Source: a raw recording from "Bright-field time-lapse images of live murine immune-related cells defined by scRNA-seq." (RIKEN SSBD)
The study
The depositors filmed single live mouse cells in bright field, then isolated each with an automated cell picker and profiled it by single-cell RNA sequencing, which gave its type. One set covers three cell lines (T cell, leukemia, hematopoietic progenitor); the other covers primary blood mononuclear cells. No treatment, stimulus or control is recorded; medium, temperature and substrate are unknown.

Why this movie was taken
It is one recording of many in a collection pairing each cell's appearance over time with its sequenced type. This cell was assigned to the hematopoietic progenitor line; the lines were imaged as a mixture (inferred from the file name). Greyscale transmitted light, Nikon Ti2-E, 20x objective, one focal plane; brightness is optical contrast and depends on focus, not a reporter. 30 frames, 1 min apart, 0 to 29 min. The field is a 32 x 32 µm crop, enlarged 4x to 0.08 µm per pixel, with fixed contrast and no averaging. The crop appears re-centred on the cell in each frame (inferred), so travel across the dish cannot be read.

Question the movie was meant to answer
What do the outline, size and internal texture of a cell of this line look like over 29 min, and do they change?

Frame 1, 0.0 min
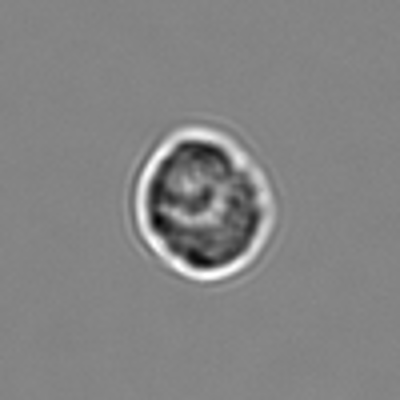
The system is one living mouse hematopoietic progenitor cell from a cultured line, later assigned by its RNA. Progenitors of this kind are generally loosely adherent or suspended, with a large nucleus in a modest volume of cytoplasm. Cortical actin and myosin tension rounds such a cell, while local weakening of the cortex or actin polymerisation lets the surface bulge or ruffle. Inside, mitochondria, vesicles and the nucleus refract light differently, which supplies the contrast here. The recording asks whether outline, size and texture hold steady or shift over half an hour without any recorded stimulus.

At the start the cell is compact and intact, roughly 10 by 12 µm, with a continuous refractile edge that suggests a sealed membrane and a rounded body standing off the substrate. It is not perfectly round: one flank is drawn into a blunt corner where the edge is weaker and beaded, probably a small ruffle or bleb, or a region of different height. The interior is heterogeneous; a pale curved band separates a rounded domain, perhaps the nucleus or one of its lobes, from granular material, but without a nuclear label that is a guess. Dense patches at the periphery may be organelles or edge refraction. The cell shows no cleavage furrow, extended tail or cluster of apoptotic blebs.

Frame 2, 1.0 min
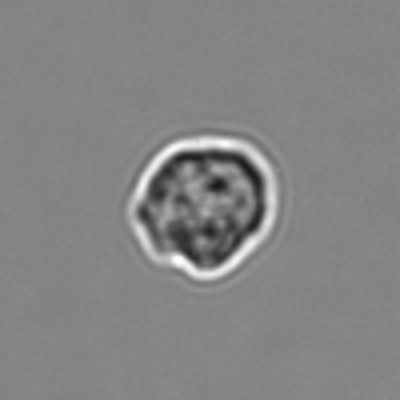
The progenitor reshapes its surface within a minute while keeping about the same projected size, which suggests redistribution of cortical tension rather than swelling or shrinkage. The taller oval becomes a broader, faceted body about 11 by 12.5 µm. The flank that had the weak, beaded edge is now smooth and convex, while on the opposite side the membrane folds into a sharp notch between two shallow bulges. Actomyosin probably pulls the cortex in at the notch as neighbouring, softer cortex yields to internal pressure, but a ruffle seen edge-on would look similar.

The interior changes as much: the pale curved band is gone, replaced by scattered dense spots. That weakens the earlier guess that the band bounded the nucleus. Cytoplasmic flow could move organelles this far in a minute, but a loosely attached cell may also have turned, bringing another face into the focal plane; one plane cannot separate these. The cell shifts only about 2 µm against the fixed background grain, so a large roll would need it to spin nearly in place. The edge stays continuous, so the cell remains intact.

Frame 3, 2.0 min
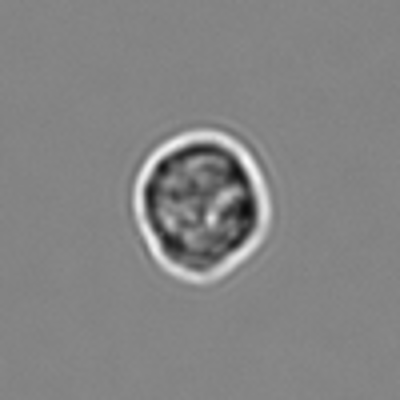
The progenitor resolves its surface fold within a minute. The sharp notch and the two bulges beside it have merged into a nearly smooth, convex outline, so the fold was a transient feature and not the start of a furrow. Local contraction probably relaxed there, or a small ruffle was drawn back into the cortex. The body is now a slightly elongated oval, about 11 by 12.5 µm, tapering to one blunt corner. Its projected area is almost unchanged, which again favours shape change or turning over a gain or loss of volume.

The interior is rearranged again: the isolated dense spots give way to curved pale streaks, one running inward from the flank, with dense material along the periphery. A pale band was also present at the start, so a lasting structure such as a nuclear fold may have returned to focus as the cell turned, but its identity is a guess and organelle movement remains possible.

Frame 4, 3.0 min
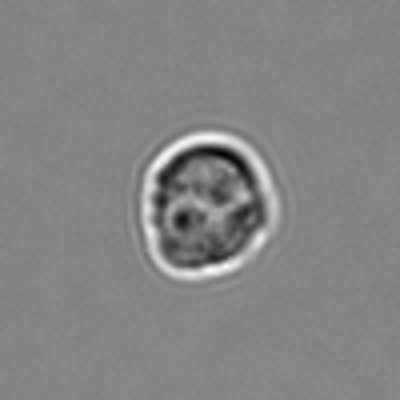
The progenitor keeps remodelling its cortex at nearly constant projected size, now about 11 by 12 µm. The blunt corner present a minute ago has flattened into a broad, gently curved margin, and a new shoulder projects from the adjacent flank, where the bright edge is weaker and slightly stepped. The flank across from it is straighter and beaded inside. A small ruffle or shallow bleb at the shoulder would fit, as would membrane lying at another height, so these corners look short-lived rather than a fixed front or rear.

Inside, the pale streak keeps roughly its place and now joins a branched band below a smooth-edged, rounded domain. That persistence argues against a large roll this minute and makes a nuclear boundary or fold somewhat more plausible, though still a guess. A round dense spot about 1.5 µm wide, ringed by paler material, has come into view; it could be a vacuole, granule or nucleolus, either moved or newly in focus.

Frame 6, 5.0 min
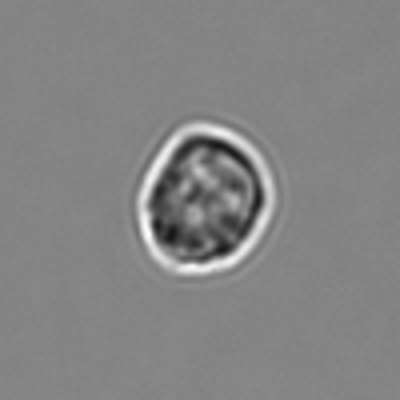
The progenitor keeps shifting its surface curvature without settling on a front or rear. The shoulder flattens within the first minute while a corner forms on the opposite flank. By 5 min that corner has softened, the flank above it has straightened, and the cell tapers to a blunt end. Its outline stays continuous at about 11 by 12 µm, so shape changes with little net change in projected size. Shifting actomyosin tension probably drives this, though slow turning of an irregular cell would also move the corners.

The interior reorganises too. A dense spot, probably the one seen at 3 min, lies nearer the middle a minute later and is then no longer distinct, while dense patches gather near the margin at the broad end. Organelle movement or tilt out of focus could explain this. The branched band has broken into pale patches, which weakens its reading as a nuclear boundary. A smooth pale arc inside one flank lasts through the final minute; it may be a nuclear edge or edge diffraction.

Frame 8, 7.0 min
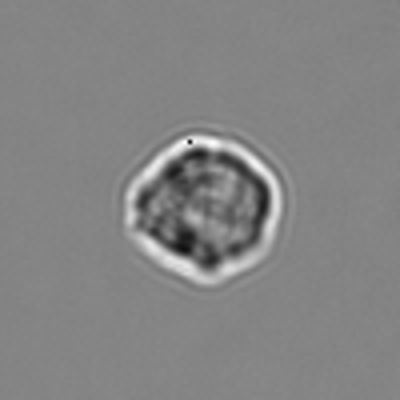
The progenitor's cortex becomes more active, first puckering and then pulling into a faceted shape. By 6 min shallow dents separate low bulges along one end and the adjoining flank, as expected if actomyosin tension varies over a few micrometres, although small ruffles would look similar. A minute later these dents have smoothed out and the cell is a blunt polygon. One corner holds dense material, while another has a weaker, stepped edge. No extended protrusion or cleavage furrow forms.

The cell also turned in the image plane over the last minute: its internal texture matches the earlier frame best after about 45° of rotation, and the outline fits a similar turn. Part of the apparent reshaping is therefore a change of orientation. Its projected area rises by about 6%. Slight flattening is more likely than swelling, but height is unseen and the broad, softer rim suggests a focus shift that could exaggerate the change.

Inside, coarse patches give way to a finer-textured, rounded region beside denser granular material. This could be an off-centre nucleus with organelle-rich cytoplasm, but that remains a guess.

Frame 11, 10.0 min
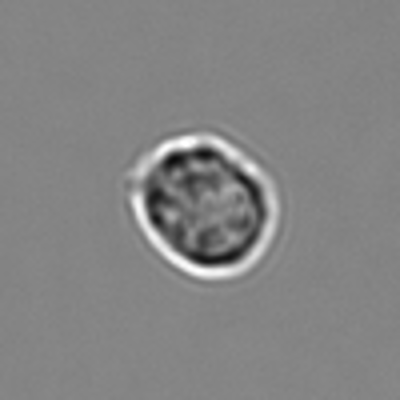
The progenitor pushes out a short, broad lobe and largely draws it back within two minutes. At 8 min the side that carried the weak, stepped corner extends as a blunt lobe with a fainter rim, while the adjoining flank pinches inward. Cytoplasm probably flowed into a locally weakened cortex as actomyosin contracted beside it; actin-driven protrusion is an alternative. By 9 min the lobe is a ragged corner, and by 10 min only a faint nub remains, perhaps a membrane remnant or ruffle, on a smooth oval body.

The cell is now about 10 by 12 µm, so the earlier broadening was temporary, arguing against sustained swelling. Rounding up, turning or refocusing could each contribute.

A ring about 2 µm wide at the lobe's base at 8 min, possibly a vacuole, is not distinct a minute later. The fine-textured region also loses its clear limits, so its reading as a nucleus gains no support.

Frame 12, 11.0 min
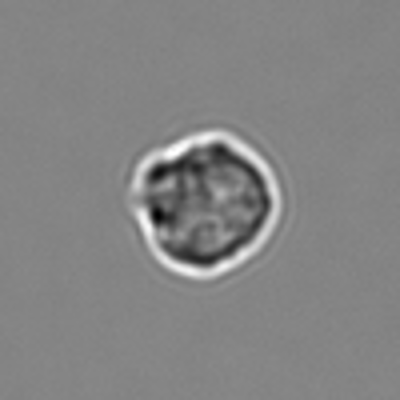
The progenitor's cortex puckers again after its brief smoothing, while the remnant of the retracted lobe stays in place. The smooth oval has become a faceted body about 11.5 by 12 µm, with a shallow dent between a low shoulder beside the nub and a blunt corner farther along. Uneven actomyosin tension probably draws in the dent, while turning could also expose a different profile. Projected area changes by only about 4%, so there is no sign of sustained swelling or shrinkage.

The faint nub still interrupts the bright rim, now between two dense peripheral patches. Its persistence makes a lasting local feature more likely, perhaps a membrane fold or tether or a weak patch of cortex, and argues against a large roll this minute. It is not evidence of a settled front or rear.

Inside, a pale arc partly encloses a domain about 2.5 µm wide, where a dense patch with a pale border lay before. It may be the same vacuole or nuclear lobe, slightly refocused, but its identity is unresolved.

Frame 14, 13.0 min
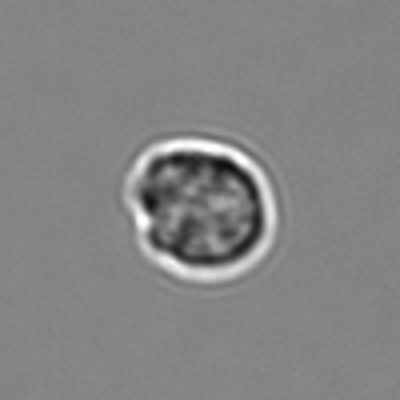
The progenitor smooths most of its cortex while one flank, where the lobe retracted, stays irregular. By 12 min the nub has been absorbed into a broad, faint-edged shoulder with a shallow dent beside it, while the rest of the cell is still faceted. A minute later the opposite flank has rounded, the dent has deepened and a second shallow dent has formed nearby. Actomyosin probably draws the membrane in at the dents while softer cortex bulges between them; a folded ruffle or slight tilt would look similar. The nub was therefore less lasting than I suggested, but repeated remodelling hints at locally weak cortex. Projected size barely changes.

Inside, the arc-bounded domain is lost by 12 min, when fine curved streaks line the opposite flank, and these give way to coarse mottling by 13 min. Organelle movement or tilt could cause this, and the thicker rim suggests that focus also contributes. The domain's loss gives no support to a stable vacuole or nuclear lobe.

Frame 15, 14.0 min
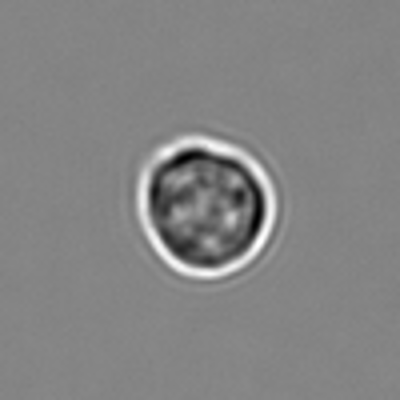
The progenitor rounds up, resolving the dents on the flank where the lobe had retracted. That flank is now a smooth, convex margin, while a low bulge with shallow dips on either side appears at the adjoining end. Actomyosin tension probably evened out along the first flank as softer cortex yielded beside it. Alternatively, the cell turned and carried the bulge between its two dents to a new position. Either way, the irregularity left the flank within a minute, which weakens my suggestion of locally weak cortex fixed there.

The cell narrows from about 12 to 11 µm across the smoothed flank and keeps its other dimension, so losing the shoulder explains most of the change. The thinner, crisper rim suggests that focus also contributes.

A dense crescent underlies the new bulge, perhaps partly edge refraction. Inside, a dense spot about 1 µm wide appears near the opposite flank, but movement of a granule cannot be separated from tilt into focus.

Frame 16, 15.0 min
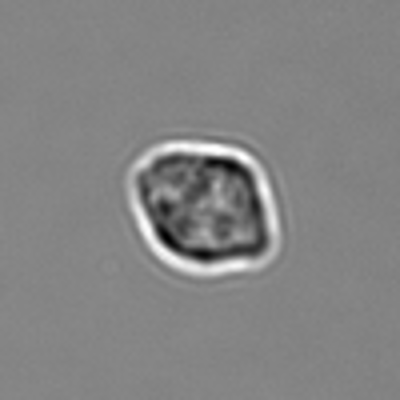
The progenitor travels about 13 µm within a minute, more than its own length and far beyond its earlier steps of 3 µm or less, and stretches along its path. The crop follows the cell, so this travel is read from the shift of the fixed background grain. The cell draws out toward two opposite corners, spanning about 13.5 µm from corner to corner and 10.5 to 11 µm across, compared with about 11 by 12 µm before. This long axis lies within about 5° of the direction of travel. Amoeboid crawling would fit; T cells in lymph nodes average more than 10 µm/min [PMC4865483]. A cell that lost a weak attachment and drifted, dragging against its last contacts, would fit too, and with no second object in view a shift of the dish cannot be excluded.

The rim is weaker at both corners, as expected if the membrane there is thinner or lower, and a shallow dent lies beside one of them. Without a waist between the ends, this is not a dividing shape.

The earlier bulge and its dense crescent are gone, and dense patches now line the margins between the corners. A dense spot again lies near one flank, but a cell that moved this far may have rolled, so it cannot be matched to the earlier one.

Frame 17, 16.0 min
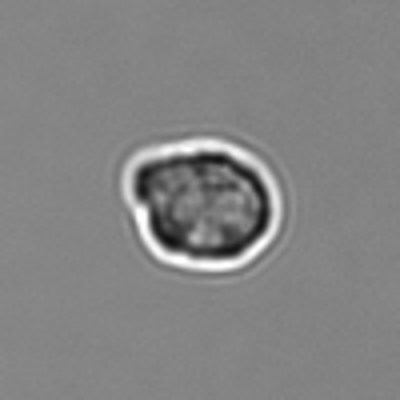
The progenitor moves another 8 to 9 µm in almost the same direction and turns its two-cornered shape into a one-sided one. The leading corner is absorbed into a smooth, convex margin, while the corner at the trailing side rounds out into a blunt lobe about 4 µm wide. A smooth front with a lobe behind resembles a migrating leukocyte, whose rear forms a uropod (seen in T cells and other hematopoietic cells [PMC2794375]). A passive cell dragged off a sticky contact could look similar, so crawling is not established.

A sharp notch sets the lobe off from the flank beside it, where the rim steps abruptly from faint to bright. Contraction there may squeeze cytoplasm into the lobe, or a tilt may bring a fold into profile. The cell still spans roughly 11 by 13 µm, so volume need not have changed.

Dense material now fills the lobe's edge, consistent with cytoplasm held there, though edge refraction contributes. The dense spot near that flank is no longer distinct, and the interior looks finer and paler within a more continuous dark margin, which could reflect organelle movement, rolling or a shift in focus.

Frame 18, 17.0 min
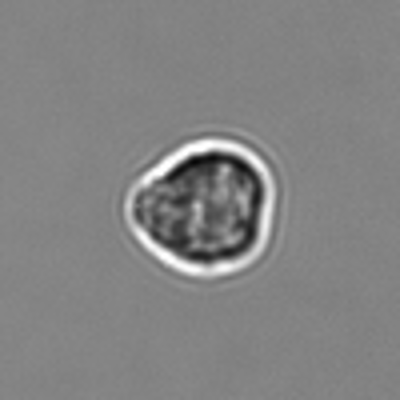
The progenitor travels about 10 µm more along the same line, with a blunt, tapered end roughly at its trailing side and a broad margin leading. Its one-sided shape has now accompanied two minutes of directed movement, so front and rear are at least temporarily distinct, whether the cell crawls or is carried.

The lobe has been remodelled into the taper. A turn of about 30° in the image plane would carry the earlier lobe close to the new tip and accounts for most of the change in outline, although the internal texture does not confirm it. Turning alone does not explain the notch, which has filled into a straight, sloping margin, while the flank on the lobe's other side has drawn in and now carries the abrupt step in the rim. Softer cortex probably yielded at the notch as actomyosin tightened across the lobe, but a roll out of plane could also give this profile. The cell shortens from about 13 to 12 µm with little change in width, so there is no sign of swelling.

The lobe's dense edge has thinned and its interior now looks granular, consistent with organelles entering it, though refocusing could expose the same texture. Elsewhere pale streaks replace the finer mottling.

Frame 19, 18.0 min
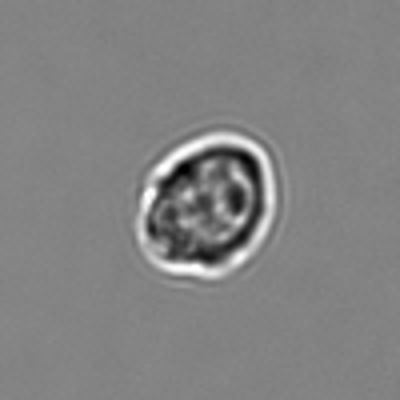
The progenitor slows, moving only about 3 µm this minute, and its tapered trailing end blunts into a broad, rounded one. The one-sided shape thus fades as the run of travel ends, as expected if the taper was the rear of a crawling cell or was drawn out by drag. The tip is gone, and the margin beside it bulges out where the flank had sloped straight, with a shallow dent between this bulge and a low corner. The other flank still carries the rim's step, now a small break. Actomyosin may have tightened around the old tip and pushed cytoplasm into softer cortex beside it; a further turn of about 30° in the same direction would explain part of the new outline. The cell is now an oval of about 10.5 by 13 µm, with no sign of swelling.

Inside, a dense oval body about 1.5 by 2.5 µm appears near the far flank, cupped by a pale arc, with smaller dense spots toward the middle. A nucleus with nucleoli, or a vacuole, would fit, but its identity is a guess. The texture cannot be matched to the frame before, so rolling or refocusing may have helped reveal it, along with any organelle movement.

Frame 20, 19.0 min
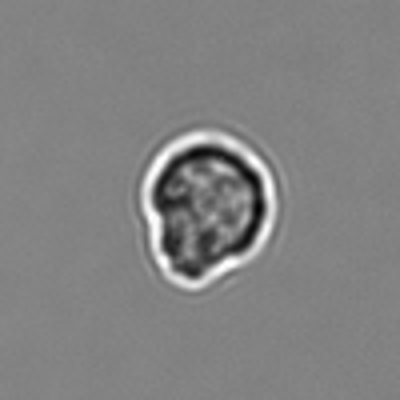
The progenitor has stopped travelling, shifting less than 1 µm, yet it becomes one-sided again. A blunt lobe about 5 µm wide extends from near the end that had rounded off a minute ago, while the rest of the body rounds into a smooth dome. Shallow dents flank the lobe on both sides, so actomyosin probably tightens around its base and drives cytoplasm into softer cortex at the tip. Actin-driven protrusion, or a turn bringing the old low corner into profile, would look similar. The cell stays near 13 µm long and 10.5 to 11 µm wide, with no sign of swelling. The dents are unequal and shallow, so they do not make a furrow. The lobe lies close to the former trailing end, so it may be the same region reshaped; without travel, it is not acting as a front.

Inside, the dense oval body is no longer distinct, which weakens its reading as a stable nuclear feature or vacuole. A finer, paler domain now fills the dome and coarse dense patches lie in the lobe and at its base, perhaps nucleus and organelle-rich cytoplasm, although rolling or refocusing could contribute.

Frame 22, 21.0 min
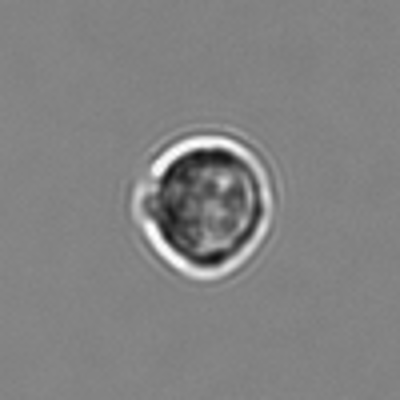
The progenitor broadens its lobe and then largely draws it back, repeating the sequence seen at 8 to 10 min. By 20 min the lobe is shorter and blunter, with a sharper notch on one side and a faint rim on the other. A dense, broken line crosses its base, and its interior is paler than at 19 min. Cytoplasm probably flowed into weakly supported membrane while organelles stayed behind the base, as in a broad bleb, although a ruffle overlying the body would look similar.

By 21 min the body has rounded to about 10.5 by 11.5 µm, leaving a faint-edged nub about 3 µm wide and 1 µm high. The cell probably also turned about 45° in the image plane, because that rotation best aligns its internal texture and carries the lobe to where the nub lies. The nub is therefore probably the remnant of the lobe, withdrawn by cortical contraction, although a fresh small bleb or partial hiding by tilt remains possible. The cell moves less than 2 µm over these two minutes, so the lobe extended and withdrew without pulling it along.

Granular material now lies toward the nub and a paler domain opposite, loosely consistent with the suggested organelle-nucleus split, but refocusing could contribute.

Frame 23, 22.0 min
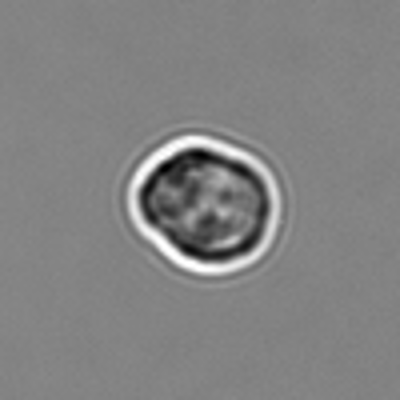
The progenitor absorbs the nub into a broad bulge of the cell body, so the membrane there changes from a thin, faint-edged projection into a thick, fully refractile margin. A shallow dent lies beside the bulge and another indents the far flank. The second dent appears where the margin was convex a minute ago. Uneven actomyosin tension probably pushed cytoplasm outward beneath the nub until the two merged, much as an earlier nub joined a shoulder at 12 min. Tilt could also hide a small nub behind the body. The cell widens from about 11 to 12 µm along this axis and shortens slightly across it, which points to reshaping, although the thicker dark margin suggests refocusing too.

Dense patches now occupy the bulge, consistent with organelles following the cytoplasm. The opposite part stays paler, with a bright arc along its edge, modestly supporting the organelle-nucleus split, but dense spots within it keep this a guess.

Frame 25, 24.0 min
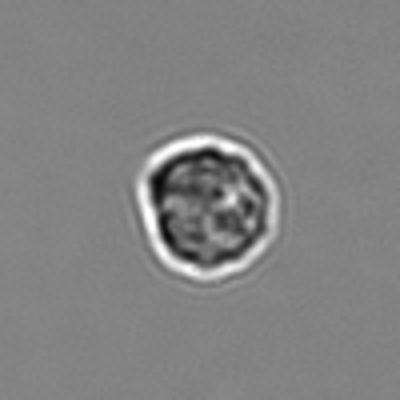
The progenitor draws its broad bulge in over two minutes, another protrusion that does not become a lasting front. By 23 min the bulge has narrowed to a blunt corner over a dense wedge, with a shallow dent beside it. The earlier dent on the adjoining flank has nearly straightened, leaving a small break in the rim. By 24 min the corner is lower and the cell is a rounded polygon, about 11.5 µm across instead of 11 by 12 µm. Actomyosin probably tightened around the bulge and pushed cytoplasm back into the body, although turning could also foreshorten it. Size barely changes, so swelling is unlikely.

The dense wedge persists at the corner, perhaps organelles left there or edge refraction. Opposite it, the pale domain and bright arc give way to mottling, then coarse dense spots beside a bright one about 1 µm wide. This weakens the organelle-nucleus split I favoured at 22 min. Organelles may have moved, but the thinner rim suggests refocusing contributes.

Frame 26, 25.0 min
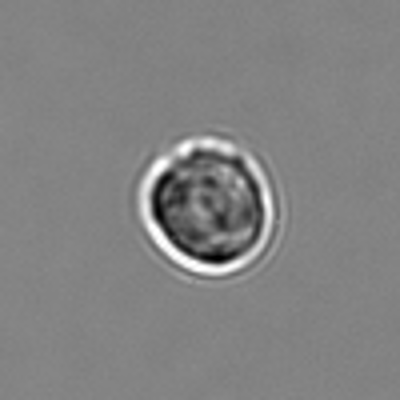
The progenitor starts another small protrusion while the rest of its cortex smooths. A low, broad cap about 5 µm wide and 1 µm high rises from a margin that was smooth at 24 min, next to the old blunt corner. Its rim is weaker and beaded, and a sharp step separates it from the corner's flank, which is now evenly convex. Cytoplasm probably pushed into locally softened cortex as tension evened out elsewhere, giving a shallow bleb. A ruffle would also explain the beading, and turning could bring a fold into profile. The body's projected area falls by about 8%. Rounding up could contribute, but the rim is also thinner, and across the recording so far apparent size has tended to rise and fall with rim thickness, so much of this is probably focus and not volume loss.

The dense wedge has merged into a continuous dark margin, which favours edge refraction over organelles stranded at the corner. The bright spot is gone, and pale arcs now curve around dense spots near the middle. Organelles may have moved, but tilt or refocusing could account for this, and no nuclear boundary is clear.

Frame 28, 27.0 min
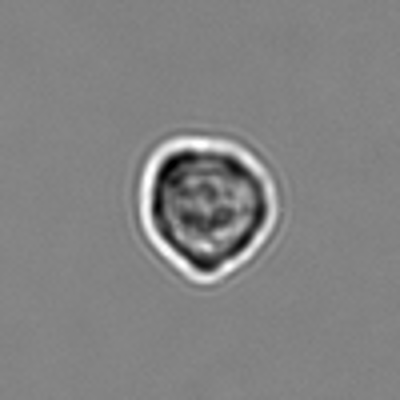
The progenitor withdraws its shallow cap within a minute and protrudes on another flank, so protrusive activity still does not settle into a front. By 26 min the cap's margin is continuous again, while far around the cell a thin flap about 4 to 5 µm long and 1 µm deep has a very faint outer edge. A pale band separates it from the body. Membrane lifting off the cortex, with the old cortex left at its base, would fit a bleb; a thin ruffle or a roll carrying the cap round remains possible.

By 27 min the flap is gone. That flank is straight and fully refractile, and a blunt corner projects beside it, lengthening the cell from about 11 to 12 µm. Actomyosin probably drew the flap in and pushed cytoplasm toward the corner. The small size increase could come partly from refocusing, since the rim is thicker.

Coarse dense patches now cluster centrally within paler material, perhaps a nucleus with nucleoli, but earlier domains of this kind did not last.

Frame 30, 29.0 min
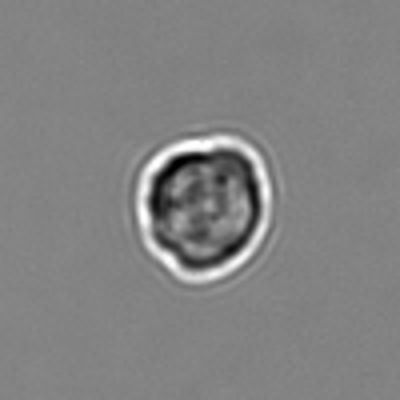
The progenitor draws in its blunt corner, then puckers again, so the recording ends with the cortex still active while the cell stays in place. By 28 min the corner has become a broad convex margin and an adjoining flank has straightened. By 29 min a shallow dent indents the flank near the old corner, and a low bulge with a stepped rim rises on the far side. Actomyosin probably tightens at the dents while softer cortex yields beside them, though turning could contribute. The dents are shallow and there is no waist, so this is not a cleavage furrow. Size stays near 11 by 12 µm.

The central dense patches merge into a darker one about 1.5 µm wide, then fade into finer mottling with a small spot near the bulge. Organelle movement or refocusing could explain this, and the nuclear reading gains no support.

Over 29 min, outline and texture changed repeatedly, while projected area varied by only about 4% around its mean, largely in step with rim thickness, and no rupture was seen. The one sustained polarity accompanied a run of about 35 µm between 14 and 18 min; before and after it the cell reshaped with little net travel. Unstable cortical tension could explain the reshaping, but no molecule was labelled, and turning and focus contribute.

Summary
This hematopoietic progenitor behaves as a soft, rounded body that reshapes mostly in place, apart from one burst of travel. Its outline probably reflects a balance between cortical actomyosin tension, internal pressure and local membrane yielding; no molecule was labelled. It starts as a compact oval (0 min), forms and loses a notch by 2 min, then shifts its corners and becomes a blunt polygon by 7 min, partly by turning about 45°. A broad lobe extends at 8 min and is nearly withdrawn by 10 min. After rounding at 14 min, the cell moves about 35 µm in four minutes along one line, as judged from the shift of the fixed background grain. It stretches along its path at 15 min, then carries a blunt lobe or taper at its trailing side (16 to 17 min), and the taper blunts as it slows at 18 min. Another lobe appears at 19 min and shrinks to a faint-edged nub by 21 min, without travel. A shallow cap at 25 min and a thin flap at 26 min each disappear within a minute. At 29 min the cortex is still puckered. No cleavage furrow or cluster of apoptotic blebs appears, and no rupture is seen. Turning and refocusing contribute to some of these changes.

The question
The movie answers this partly. Outline clearly changes within minutes: compare the oval at 0 min, polygon at 7 min, two-cornered shape at 15 min, round body with a nub at 21 min and dented oval at 29 min. Projected size hardly changes: about 10.5 to 11.5 by 12 to 13.5 µm, with an area varying by about 4% around 109 µm². The small dips and rises follow rim thickness, so focus explains much of them; volume is unknown because height is unseen. Internal texture also changes, from a curved band at 0 min to finer mottling at 7 min and patchy spots at 29 min. In some minutes the same texture can be followed through a turn, but in most, organelle movement cannot be separated from rolling or refocusing. Three other recorded cells of this line also change outline from minute to minute, but so do a T-line and a leukemia cell, so changeable shape alone does not mark the type.

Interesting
1. The cell stays almost still for most of the recording, then runs about 35 µm between 14 and 18 min with its lobe trailing. I am fairly sure of the displacement and its timing, less so of the cause. It could be crawling with a short-lived uropod, or loss of a weak attachment followed by drift; the nub at 9 to 13 min faced roughly away from the later path and might have been such a contact. The other three cells of the line move mostly in a similar direction, which hints at flow or tilt, yet a neighbour beside one of them stays put. Inert beads in the same well, a flow-free chamber and actin or CD44 labelling would separate these.

2. Lobes extend and largely withdraw within about two minutes (8 to 10, 19 to 21 min) while the cell stays in place. The nub at 21 min and the flap at 26 min have faint outer edges, and a pale band separates the flap from the body. These may be blebs, which in other cells start without filamentous actin and are drawn back by a newly built cortex [PMC3989058], though ruffles fit too; confidence is low to moderate. Faster 3D imaging of membrane, actin and myosin, with blebbistatin and Arp2/3 inhibition, would test it.

3. At 19 to 22 min, granular material lies toward the protruding side and a paler domain opposite, possibly organelles and nucleus. Confidence is low, since the pattern is lost by 24 min. Nuclear and mitochondrial dyes with z-stacks would separate brief polarity from rolling.

